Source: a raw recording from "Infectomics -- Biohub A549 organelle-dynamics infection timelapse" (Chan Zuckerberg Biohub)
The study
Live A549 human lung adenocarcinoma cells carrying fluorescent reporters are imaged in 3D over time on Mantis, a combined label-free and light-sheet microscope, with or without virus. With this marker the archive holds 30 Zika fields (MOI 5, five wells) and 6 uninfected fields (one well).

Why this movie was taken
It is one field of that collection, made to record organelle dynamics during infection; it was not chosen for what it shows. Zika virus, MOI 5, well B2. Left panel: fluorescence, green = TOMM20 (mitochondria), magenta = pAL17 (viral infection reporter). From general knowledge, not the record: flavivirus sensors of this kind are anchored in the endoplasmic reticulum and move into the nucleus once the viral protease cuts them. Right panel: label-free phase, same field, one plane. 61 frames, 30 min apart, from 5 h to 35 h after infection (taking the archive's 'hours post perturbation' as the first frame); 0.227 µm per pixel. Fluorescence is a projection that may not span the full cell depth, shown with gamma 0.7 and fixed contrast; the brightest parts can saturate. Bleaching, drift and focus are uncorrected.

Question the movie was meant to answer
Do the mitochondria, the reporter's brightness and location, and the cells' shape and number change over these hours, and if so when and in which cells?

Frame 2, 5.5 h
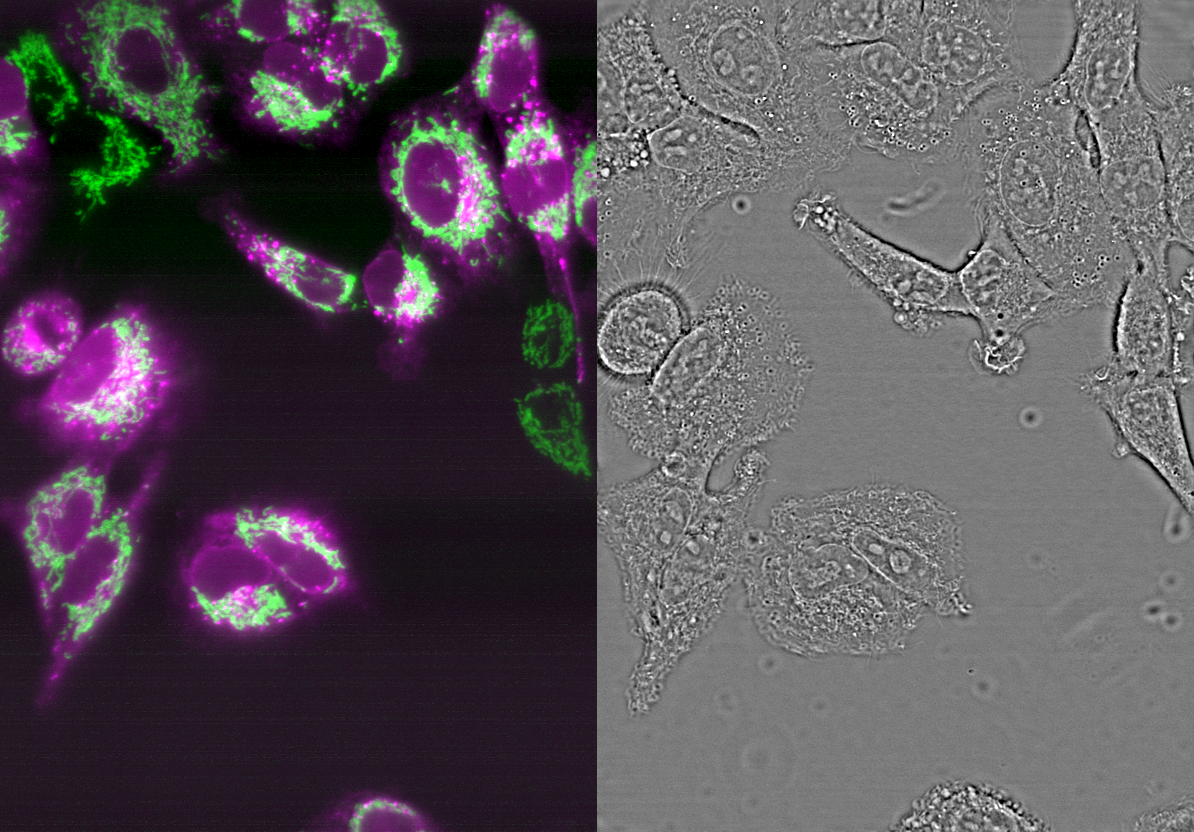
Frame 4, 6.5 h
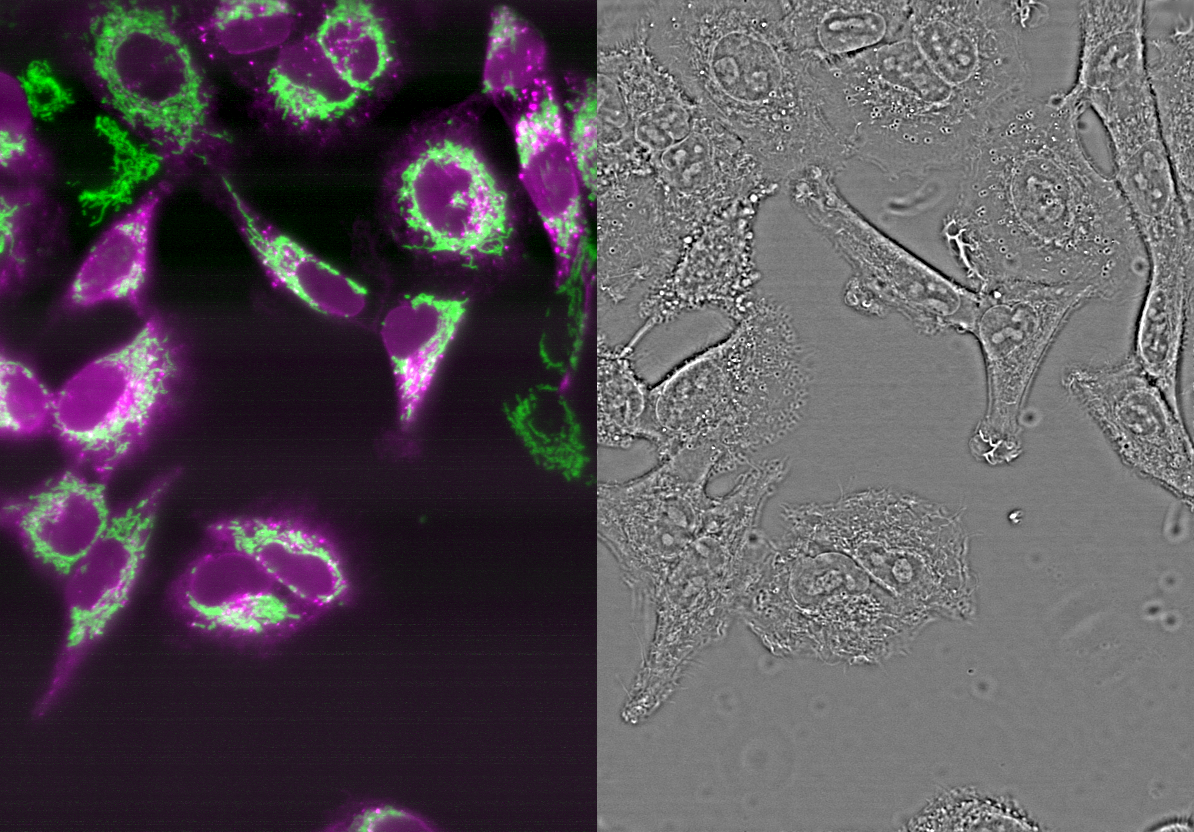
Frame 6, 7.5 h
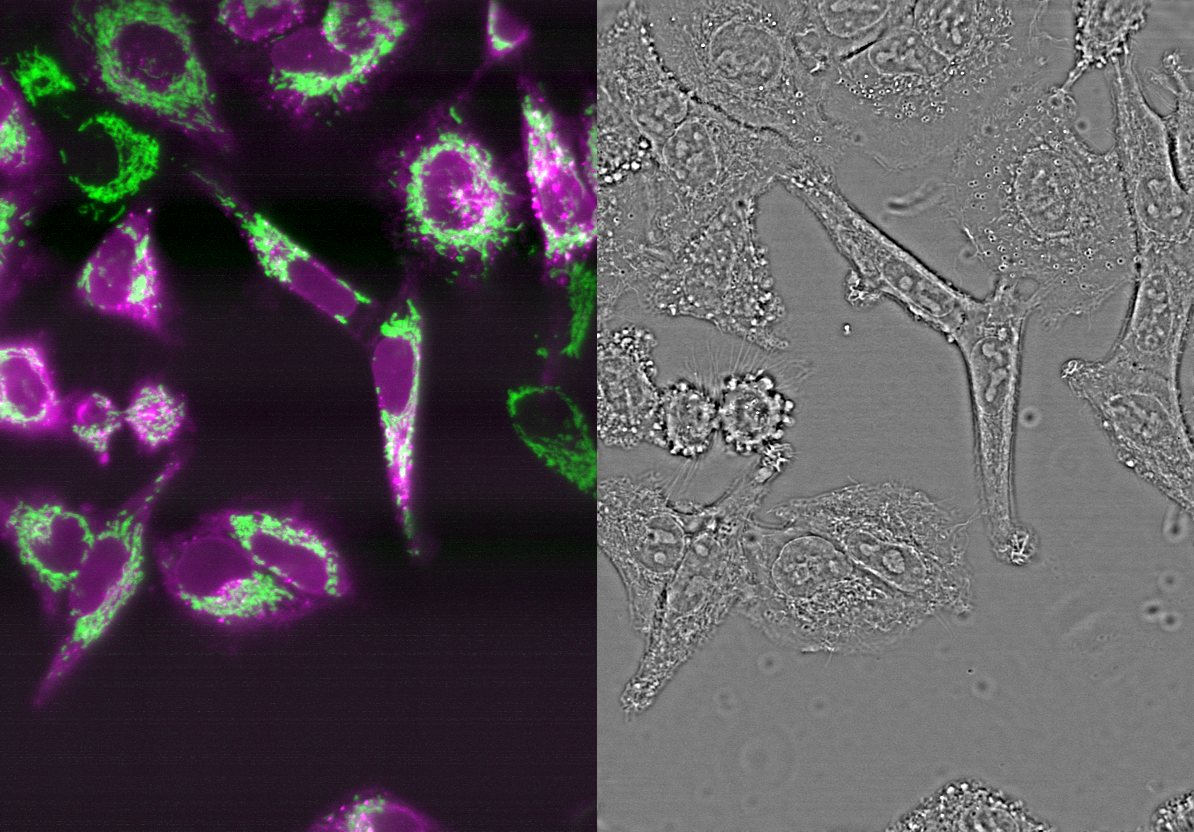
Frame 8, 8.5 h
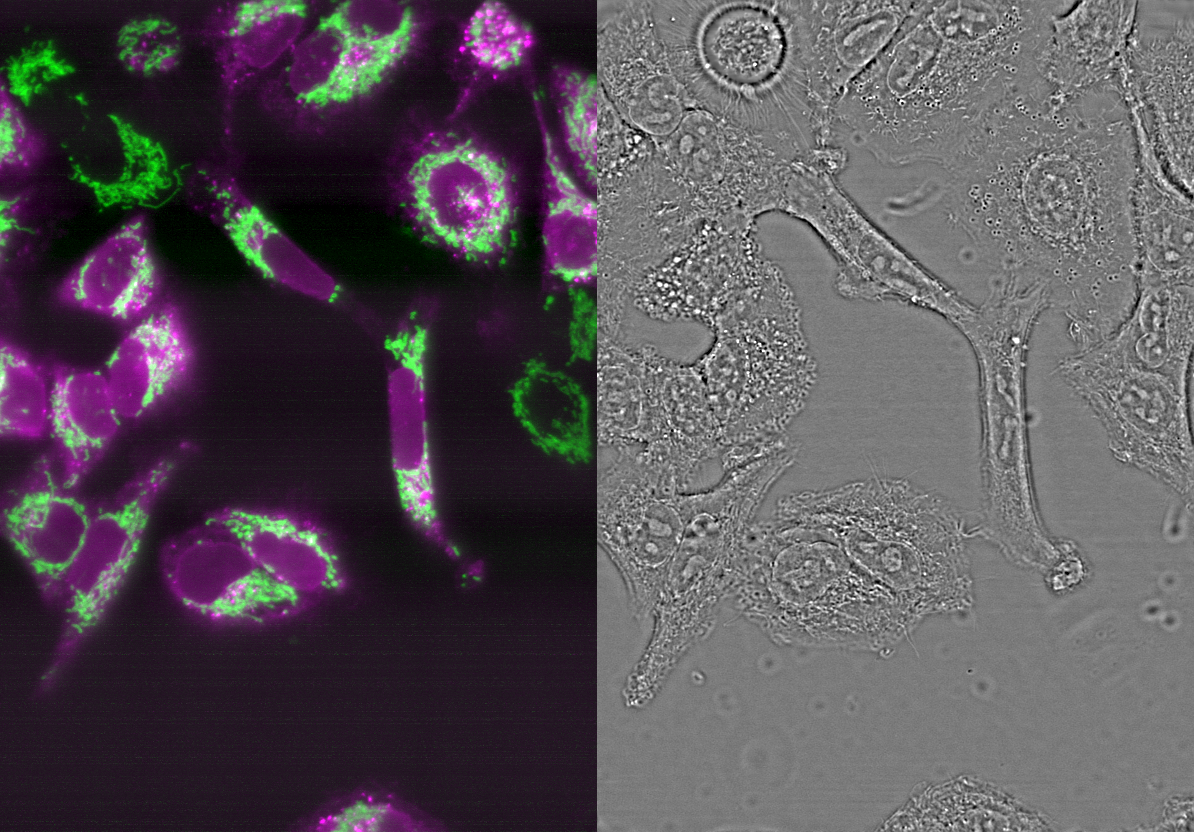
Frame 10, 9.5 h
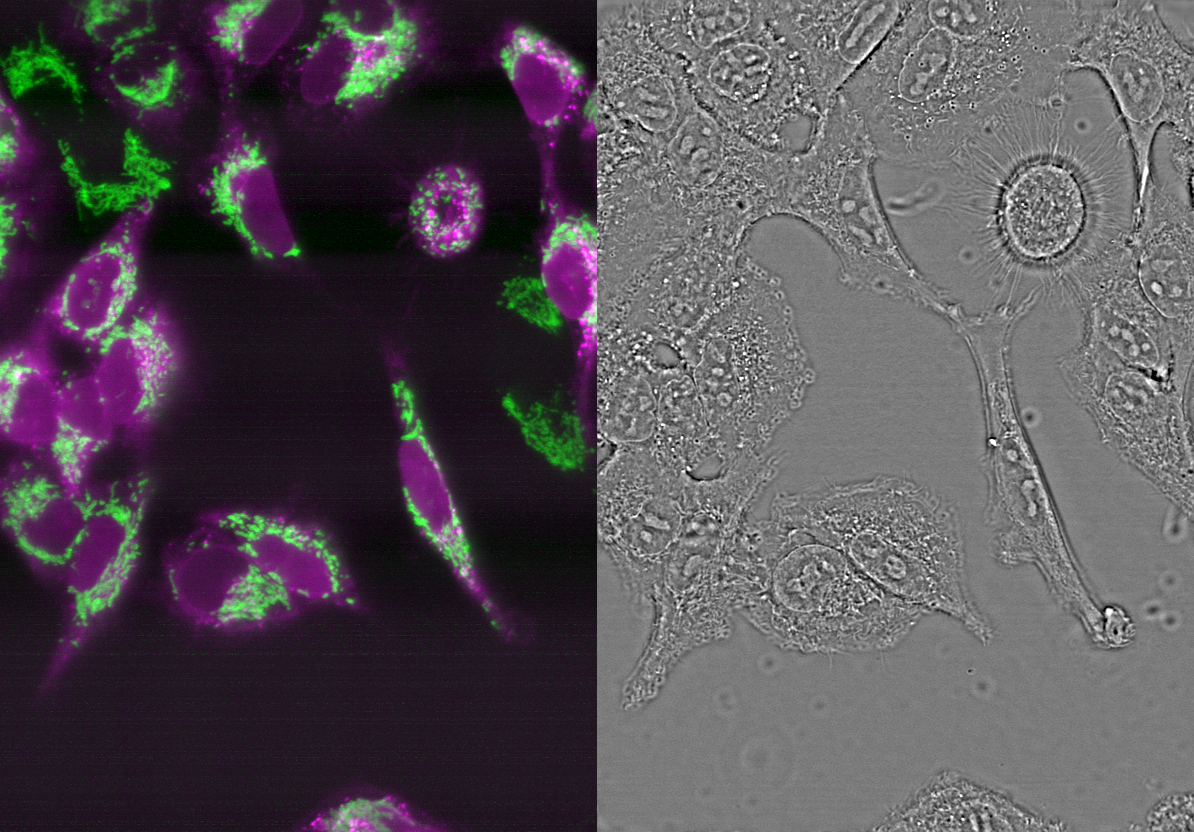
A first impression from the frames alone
Reporter switch time and survival seem to run in families: likely sister cells share fate while cells touching them do not. Seen, if my tracking holds: the two daughters of the 5.5 h division both fill their nuclei with reporter at about 12-16.5 h and die in turn, at 27.0 and 29.5 h. The two daughters of the 7.5 h division, pressed against them, keep dark, reporter-outlined nuclei for many more hours; at least one fills only at about 28-30 h and is alive at 35 h. The spindle and wedge cells start side by side, may be sisters, switch at similar times and become the two brightest long-term survivors. Inference: the state that sets infection timing (viral load received by the mother, cell-cycle phase at entry, innate state or reporter dose) may be inherited through mitosis. All pairs are few and the island is crowded, so coincidence is possible.

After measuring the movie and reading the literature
Sister cells often switch on Zika reporter together
In 7 to 9 of the 12 tracked pairs of sister cells in which at least one switched on the Zika infection reporter, both did so within two and a half hours of each other, but 3 pairs clearly differed, including one of the two pairs the finding was built on.

Tests that could not be run or went against the claim come first. Scoring was by hand and unblinded, in 5 of 30 infected fields; reporter dose was not corrected for; and without this movie the six strict switching pairs do not reach significance (p 0.07, or 0.20 under the least favourable scoring).

The question is whether the time at which a Zika-exposed cell lets its reporter into the nucleus is passed on to both daughters.

In this movie the lineages are real. The 5.5 h sisters are strikingly alike: their nuclear/cytoplasmic ratios pass 1 at about 14-14.5 h and they die about 2 h apart. The 7.5 h sisters are not: the right inner cell fills at about 26.5 h, the lower inner cell never does by 35 h. So 1 of the finding's 2 watched pairs fits. A third pair the reader did not use, from the 12.5 h division, does fit: both cross at about 25-25.5 h, while the cell touching them had crossed by 10 h. Spindle and wedge are probably sisters, about 2-4 h apart, but the division precedes the film.

Over five fields I scored 19 pairs. In 7 neither switched, which may mean uninfected or weak reporter, and these inflate the overall p value. Of the other 12, 9 switched within 2.5 h of each other (7 if ambiguous thresholds are read against the claim) and 3 clearly differed. Their mean gap, 4.2 h, is below the 6.9 h of partners shuffled within a field (p about 0.02-0.03). Restricting to watched divisions with an unswitched mother, 7 of 9 agree (5 of 9 at worst; p 0.004 or 0.014). Near non-sisters within 25 um agreed in 2 of 10 comparisons, against 8 of 11 for sisters, but they come from two fields and re-use cells. Two unrelated cells below the first pair also switch close to it. Survival shows no family pattern worth claiming. No uninfected nucleus exceeded 0.83 (27 of 27), so projection alone does not produce filling, though it blurs ratios.

Best reading: partial inheritance of the mother's infection state, with divergence in some pairs. Timing likeness is seen; whether virus, cell state or reporter dose is inherited is untested.

This is a new case of a known kind. The nearest paper opened, PMC9910831, finds interferon responder fate transiently heritable but presumes sisters from adjacency; PMC6303304 shows sister cells dying at correlated times under a drug. What is left as new is filmed sister pairs with a flavivirus reporter. The claim covers these 19 pairs only.

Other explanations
1. Shared neighbourhood instead of kinship: about 15%. For: A/B and T/O are within 4.5 h; in A4, unrelated eL-iP and eR-iP are within 1 h. Against: 2 of 10 non-sisters within 25 um are that close, against 8 of 11 sisters. Limits: neighbours come from only 2 of 5 fields, comparisons re-use the same cells (L and iQ, never switched, recur), positions are from one time about f28.

2. Shared reporter dose setting how readable the switch is: about 20%. For: in A3, 2 of 2 bright pairs switched and 3 of 3 dim pairs did not. Against: P1 and P2 started similar (perinuclear 0.41, 0.42 against 0.31, 0.43) yet diverged. No formal dose correction was run.

3. Mother already switching: true of A4g (1.05) and A3a (1.01); B3a and B3c were left out. Dropping A4g, A3a and A4i does not remove the effect (7 of 9).

4. Chance or unblinded choice and scoring: about 10%. This movie's 3 pairs alone give p about 0.07.

5. Tracking error: excluded for T, O, L, R; possible for crowded A4 and A3 cells, whose zoomed sheets could not be shown.

6. Projection or averaging: the projection may put out-of-focus ER over nuclei (baseline N/C 0.4-0.8) and could bring overlapping sisters' signals closer; it cannot easily make a nucleus brighter than its cytoplasm, and no uninfected nucleus did so. Bleaching changes absolute signal, less the ratio. 30-min sampling and sparser scoring (2-4 frames) limit timing to 1-2 h.

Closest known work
- PMC9910831 (opened at passages), the nearest: early interferon responders in poly(I:C)-transfected mouse fibroblasts; presumed sisters usually show similar IRF7 translocation; both respond in 22.85% of cases; fluctuation assay supports transiently heritable fate. Same: partial inheritance of an antiviral response. Differs: no virus, sisters presumed from adjacency rather than filmed. Left as new: filmed sister pairs and flavivirus reporter timing.
- PMC6303304 (opened at passages): time to death correlated between leukaemia sisters under vincristine (r = 0.54). Same: sister timing likeness. Differs: drug, not virus.
- PMC9640912 (opened at passages): ER-anchored flavivirus protease reporter; nuclear translocation from about 8 h in dengue, absent in mock. Same: reporter logic. Differs: no lineage passage was returned.
- PMC4697809 (opened at passages): A549 dengue/interferon time-lapse, widely different onset times; passages returned contain no sister comparison.
- PMC5826272 (abstract opening only): heterogeneous dengue/Zika RNA between cells; no lineages in the abstract.

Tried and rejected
Rejected: mis-tracking of the left island; focus jump as cause; nuclear filling in uninfected cells; family pattern of survival. Dropped: 9.5 h pair (daughters draw into one mitochondrial ring, possible shared cytoplasm), B4c (not followable), B3a and B3c (mother positive or partly so), pairs without visible reporter, uncertain A4 pairs. Counter-tests run: least favourable scoring, near non-sisters. Not done: automated lineages over 30 fields, neighbours in B3, B4 and A3, blind scoring, dose correction, other markers of infection.

